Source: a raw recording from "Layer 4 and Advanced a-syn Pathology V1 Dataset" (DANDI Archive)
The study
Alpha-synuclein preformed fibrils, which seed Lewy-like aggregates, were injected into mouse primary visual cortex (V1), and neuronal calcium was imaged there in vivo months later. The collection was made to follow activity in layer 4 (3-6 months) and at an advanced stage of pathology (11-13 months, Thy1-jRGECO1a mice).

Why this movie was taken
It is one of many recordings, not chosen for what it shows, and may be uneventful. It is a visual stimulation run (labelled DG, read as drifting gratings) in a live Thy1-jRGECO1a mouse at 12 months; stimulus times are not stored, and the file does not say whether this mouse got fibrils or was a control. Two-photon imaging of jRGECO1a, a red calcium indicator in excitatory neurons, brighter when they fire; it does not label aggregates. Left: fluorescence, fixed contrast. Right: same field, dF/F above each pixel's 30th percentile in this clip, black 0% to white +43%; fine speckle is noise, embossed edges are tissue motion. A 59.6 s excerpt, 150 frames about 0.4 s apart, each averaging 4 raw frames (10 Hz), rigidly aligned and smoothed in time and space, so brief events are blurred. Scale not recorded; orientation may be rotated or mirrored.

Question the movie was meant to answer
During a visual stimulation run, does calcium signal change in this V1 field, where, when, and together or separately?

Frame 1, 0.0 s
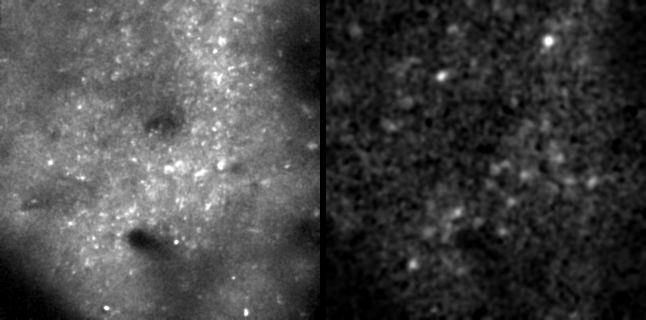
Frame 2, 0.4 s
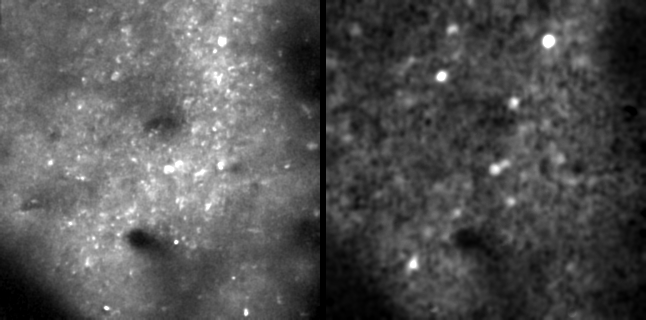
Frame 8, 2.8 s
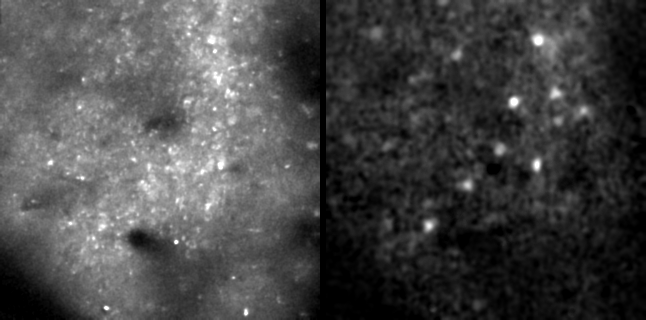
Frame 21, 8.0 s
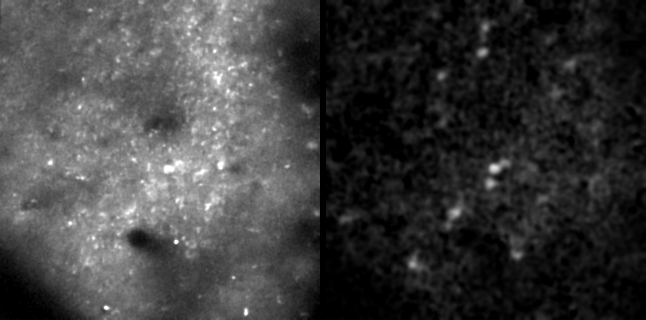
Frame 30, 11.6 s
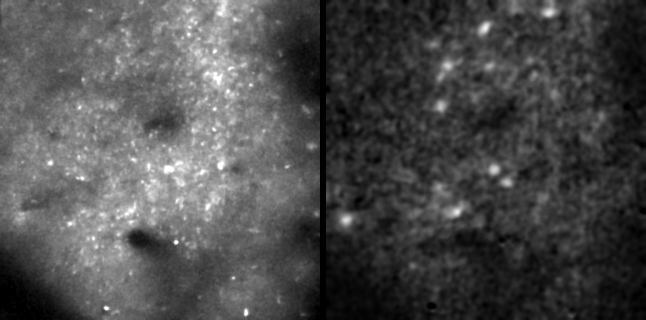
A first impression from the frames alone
A neighbour lights up in mid-cycle while the paced central site goes darker than its surroundings. Seen: a spot just left of the central site is bright at 13.6–14.0 s, 34.0 s and 57.6 s. The central site is absent at those times, and at 13.6, 14.0 and 57.6 s it is a dark oval. It is also dark at 2.8 s. These times fall about 1.6–2 s after a 4 s step, near the middle of the cycle. Inference: the two processes may prefer opposite phases of the stimulus cycle (grating versus blank, onset versus offset). The dark oval would then be the central process below its own 30th percentile, either truly silent or suppressed. Note 6 read the first instance as tissue shift. The same arrangement returning, with a gap larger than the visible movement of other puncta, makes activity worth testing, but a repeatable axial shift is not excluded.

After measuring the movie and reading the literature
Two neighbouring active spots, not shown to alternate
In one recording from mouse visual cortex, a small spot beside a busier, 4-second-paced spot flashed five times, three of them while the busy spot was quiet and once while it was bright; the spots are separate sources, but opposite timing is not shown, and the busy spot's darkness is its ordinary resting level.

The decisive tests, a stimulus log and more cycles at raw 10 Hz, cannot be run here. The tests that could be run do not establish that the two spots alternate.

What is seen: a spot 17 px left of the paced central site brightens five times in 59.6 s, at 13.6, 29.2, 34.0, 55.2 and 57.6 s. The reader listed three of these. The central site is low at three of five, mid-rise at one and bright at one. Seed maps give two compact footprints, and displacement at the events is about 0.35 px or less. The neighbour's five rises survive regression of displacement and focus measures. So the two are separate sources, not one object shifted sideways. Focus is not fully excluded: whole-image sharpness is low at two of five events, though measures from stable puncta are unrelated to either site.

The negative correlation is fragile. It is -0.29 with annulus subtraction, but about zero raw or with global subtraction. Local normalisation biases near pairs negative in the spontaneous movie as well. All five windows with a neighbour event contain a central dip, but so do 11 of 15 windows.

Phase is unresolved. The central site is paced (p = 0.003-0.013). The neighbour's events average 1.7 s after the step, with p = 0.20. Five events drawn from the central site's own peaks would pass this test only 31% of the time, so opposite phase is neither shown nor refuted.

The dark oval needs no suppression. The central site reaches the same floor at 46.8-48.4 s with the neighbour silent. The display helps create the oval: the 30th-percentile baseline lies above the floor of a mostly active site, and the surround is usually brighter. Averaging four frames and smoothing blur event timing by roughly a second (inference) and cannot create two sites; the excerpt leaves only 15 cycles.

Population context: sites paced at 4.0 s number 26 of 140 here and 28 of 139, 57 of 166 and 38 of 165 in the other grating movies, against 1 of 117 and 0 of 147 in spontaneous movies. A 4 s stimulus cycle is therefore likely, by inference. Opposite groups (11 and 10 sites) exist in this movie without background removal, weakly in the same mouse's other grating movie, and not in the two other mice.

The record does not report this, and no dataset paper was found. Onset and offset preference (PMC9072422) and diverse tuning of neighbours (PMC4974656) are known in mouse V1. Nothing new is established, and nothing here bears on fibrils.

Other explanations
1. L is an opposite-phase (offset- or blank-preferring) cell, about 15%, a narrower form of the best explanation. Needed tests: stimulus log and more cycles, neither available. For: mean event phase 1.7 s against about 0.1 s for C; an opposite group of 10 sites exists in this movie. Against: p = 0.20 with 5 events, L's fold p up to 0.23, C high at 1 of 5 events. Low power (31%) means this is not refuted.
2. L silences C, or reciprocal inhibition: <3%. Against: indicator described as excitatory-neuron only; C reaches the same floor without L; both bright at 29.2 s.
3. Lateral tissue shift: <3%. Against: sub-pixel displacement, 17 px separation, and joint brightness at 29.2 s. For: some embossing at 13.6 s (gradient correlation -0.29; 0.18 or less at the other four).
4. Axial shift: about 10%. For: low whole-image sharpness at 13.6 and 57.6 s; stable-puncta contrast is also low at 29.2 and 34.0 s (18th and 10th percentile). Against: stable-puncta measures are ordinary at 13.6, 55.2 and 57.6 s, and L's rises survive their regression.
5. Annulus subtraction makes the negative correlation: about 60% that it accounts for most of r (not for L's rises). For: r is about zero raw or with global subtraction, and the effect follows subtraction from C; nearby pairs are biased negative in general, spontaneous movie included. Against: subtraction may also uncover a real relation hidden by shared neuropil.

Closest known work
Nearest opened: PMC9072422 (one passage from abstract and introduction returned). Same: mouse V1 neurons prefer light onset or offset, and these cluster. Differs: known stimuli, ON/OFF domain mapping, no fibril model. Left as new: nothing established; only an unproven example in a 12-month fibril-study mouse.
PMC4974656 (passages opened): same, diverse tuning among V1 neighbours with weak clustering (length constant about 38 um). Differs: orientation and spatial frequency, not cycle timing.
PMC6181368 (passages opened): same indicator line, V1, drifting gratings. Differs: anaesthetised two-photon imaging; the passages read do not describe opposite-phase neighbours.
PMC8643497 (passages opened): fibril-seeded mice and pairwise correlations (raised during whisking, unchanged when stationary). Differs: S1, striatal injection.
PMC5823956 (search result only, not opened): neuropil decontamination.

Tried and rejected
First registration script failed; replaced. Pair not locatable in same-mouse movies. Apparent opposite groups in mice 1229 and 1163 rejected as products of global regression: without it their paced sites fall in one phase group (53 of 53 and 152 of 152), because the field-wide signal itself is paced. Suppression of C below its floor rejected. Lateral motion rejected. Alternation as a robust result rejected after trying other background treatments. Whole-cycle shifts gave mean r -0.05 but ranged from -0.26 to +0.25, so the zero-shift -0.29 is only just outside them. Not runnable: raw 10 Hz traces, the other 900 raw frames, stimulus logs.

